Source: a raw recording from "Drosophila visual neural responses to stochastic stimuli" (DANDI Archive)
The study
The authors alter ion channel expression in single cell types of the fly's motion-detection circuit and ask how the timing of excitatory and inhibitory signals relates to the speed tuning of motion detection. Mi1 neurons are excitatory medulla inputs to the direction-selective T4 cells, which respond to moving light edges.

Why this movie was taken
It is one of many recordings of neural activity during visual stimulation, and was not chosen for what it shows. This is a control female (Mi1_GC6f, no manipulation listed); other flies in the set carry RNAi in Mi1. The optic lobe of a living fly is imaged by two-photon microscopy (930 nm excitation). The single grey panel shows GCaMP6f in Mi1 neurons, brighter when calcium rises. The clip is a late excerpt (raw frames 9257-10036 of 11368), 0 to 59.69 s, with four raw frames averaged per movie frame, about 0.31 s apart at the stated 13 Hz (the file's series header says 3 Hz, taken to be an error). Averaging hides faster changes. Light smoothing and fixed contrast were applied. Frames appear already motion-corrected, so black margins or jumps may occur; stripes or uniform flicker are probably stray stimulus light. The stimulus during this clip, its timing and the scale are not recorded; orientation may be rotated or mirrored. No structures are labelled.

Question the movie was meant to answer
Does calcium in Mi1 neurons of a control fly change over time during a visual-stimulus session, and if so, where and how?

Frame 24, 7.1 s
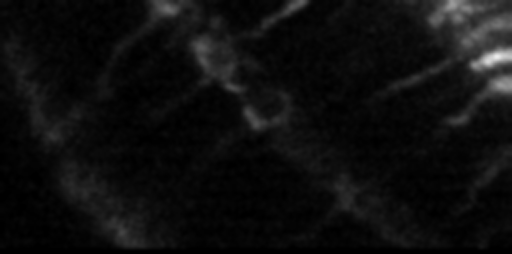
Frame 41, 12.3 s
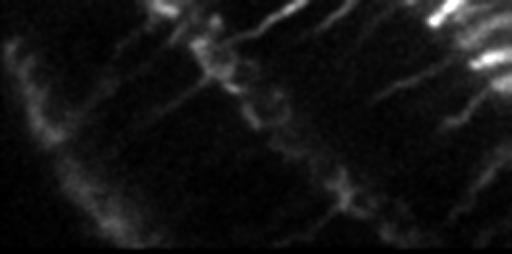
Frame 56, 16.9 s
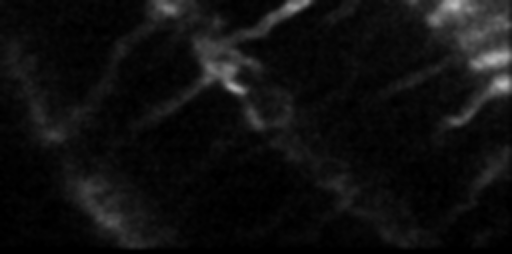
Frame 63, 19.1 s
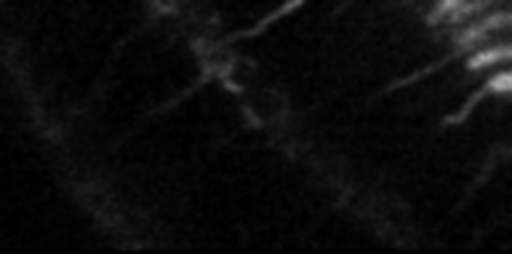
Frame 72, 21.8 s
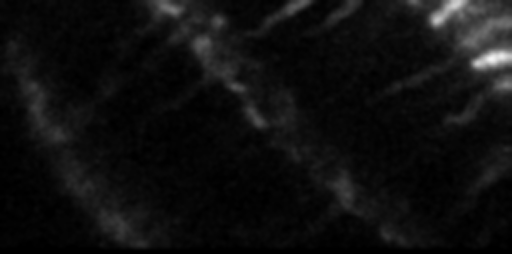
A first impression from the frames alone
A dip and rebound recurs at nearly the same phase, just before the calcium falls. Seen (timings from the notes): the bands dim and then recover at about 5.2-5.5 then 5.8-6.2 s, 25.5 then 26.2 s, 45.5-45.8 then 46.2 s, and 55.4 then 56.0 s, each shortly before the decline. Those spacings are close to multiples of ten seconds. The second cycle dips earlier (13.8-14.2 s, recovered by 15.1 s) and the fourth has no noted dip, so it is not universal. The earlier notes treated these as separate one-frame dips. Inference: a repeated or frozen stimulus segment could imprint fine structure on every cycle. Movement locked to the stimulus is the main alternative.

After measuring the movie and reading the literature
Late calcium dips tend to follow darker flicker
In this fly the brief calcium dips late in the active phases are real, but they do not gather at one phase more than chance allows, and they tend to come when the randomly flickering screen has just been darker rather than from a replayed stimulus sequence.

Mi1 cells carry light-increment signals to the fly's motion detectors. In this control fly their calcium rises and falls every ten seconds, and the first reader saw a short dip and recovery just before several of the falls. Does a fixed piece of stimulus stamp that mark on each cycle?

The decisive test, regression of unaveraged traces on the stimulus file, could not be run. What follows rests on screen light that leaks into the images.

All four named late dips are there. The left band loses 28-46% and the M5 patches 16-40%, and image shifts do not explain it. Their shared phase does not survive counting: 5 of 14 dips fall in the last 0.7 s of the active phase, with 2.8 expected by chance (p 0.107), and one of six cycles has none.

Leaked light fluctuates for five seconds and is steady for the next five, in 6 of 6 cycles here and in four other recordings. I infer random flicker alternating with steady grey. The active phase is the flicker.

A frozen sequence is not supported. Leaked light should then correlate across epochs at about 0.87; it correlates at 0.16 here (p 0.034) and at -0.003 to 0.11 in the other four movies, none significant. A few high pairs leave occasional repeats possible.

The better reading is that Mi1 follows luminance. Leaked light is on average darker at and just before dips than at random flicker frames (14 dips, p 0.016), and it was low before all four named late dips. Brightness trails light by up to one frame but does not lead it; a fly with no visible response shows only the instantaneous leak. Over 22 offsets in four movies, bigger upward steps into steady light go with bigger rebounds (r 0.48).

This is a tendency, not a rule. Low light also precedes 38 of 66 non-dip frames, 4 of 14 dips had none, and using only the preceding frame the effect is p 0.125 or 0.048 depending on the trace. Only two of four other movies repeat it, and light predicts calcium in held-out epochs weakly (r 0.25-0.42). Some of each fall may be stray or scattered light, since background falls too. Averaging four frames also turns fast flicker into slow apparent dips. What is seen is correlated dimming; cause is untested.

The source paper could not be opened. Mi1's ON response (PMC13211874) and Mi1 imaged under random full-field flicker (PMC6823504) are published, so nothing about Mi1 is left as new. One fly that brightens after all six flicker ends is a loose end, not repeated in the others.

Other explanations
Frozen flicker sequence (about 5%). For: main stray correlation across 6 epochs 0.157, p 0.034; epochs 3 and 5 reach 0.78; brightness in one shorter window p 0.024. Three cross-movie pairs exceed 0.8 (max 0.91) against none in the time-reversed control (max 0.80). Against: a frozen sequence predicts about 0.87; brightness over the whole flicker p 0.111; stray in the shorter window p 0.145; other movies -0.003 to 0.108, 0 of 4 significant; pairs >0.7 are 14 against 13 reversed. A half-frozen control gives about 0.49, so it would be detected. A few shared sequences are not excluded.

Stray or scattered light without calcium change (about 10% as main cause). For: background falls with the dips; lag 0 is strongest in main; preceding-frame test is weak. Against: falls of 16-46% in pixels much brighter than the stray light (mean about 2 units); lag of one frame.

Ongoing activity not tied to light (about 8%). For: 4 of 14 dips without low light.

Contrast-offset rebound (about 4% here). For: rec_15982945 rises after 6 of 6 flicker ends (log 0.15-0.51). Against: main rises in 4 of 6, rec_15983348 0 of 4, rec_15983352 2 of 6.

Movement (about 3%). Against: residual correlation with shifts <=0.18.

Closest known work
PMC6823504 (opened) is nearest: Mi1, two-photon at about 13 Hz, full-field binary stochastic flicker, kernels recovered, Mi1 described as responding to light increments. Differs: ArcLight and iGluSnFR, not GCaMP6f; no 5 s alternation in the passages read.

PMC13211874 (opened): GCaMP6f in Mi1; transient ON response, return to baseline at light offset, fast ON and slow OFF subfields. Differs: flashes and ternary bars.

PMC11450186 and PMC8371135 were opened, background only. 

Left as new: nothing about Mi1 biology; only that leaked light in these clips reveals the stimulus cycle.

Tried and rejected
Registration failed once and was redone. A fold that included the second after the epoch gave p 0.015, but the flicker alone gave p 0.111. Shared noise across flies: tested after a 0.87 pair, no overall excess over reversed controls. Scatter as the source of the step-rebound relation: subtracting one or two times the fitted scatter left r 0.48 and 0.44; some coupling remains possible because both measures use frames before the offset. A low-light rule for dips was tried and does not separate dips from other frames. One rec_15983367 cycle had no excess stray variance (ratio 0.8).

Processing: four-frame averaging (0.31 s) hides screen updates and can turn fast random flicker into apparent slow dips; fixed contrast and 1 px smoothing would not create them; stored motion correction cannot be inspected; the 60 s excerpt gives only six cycles.

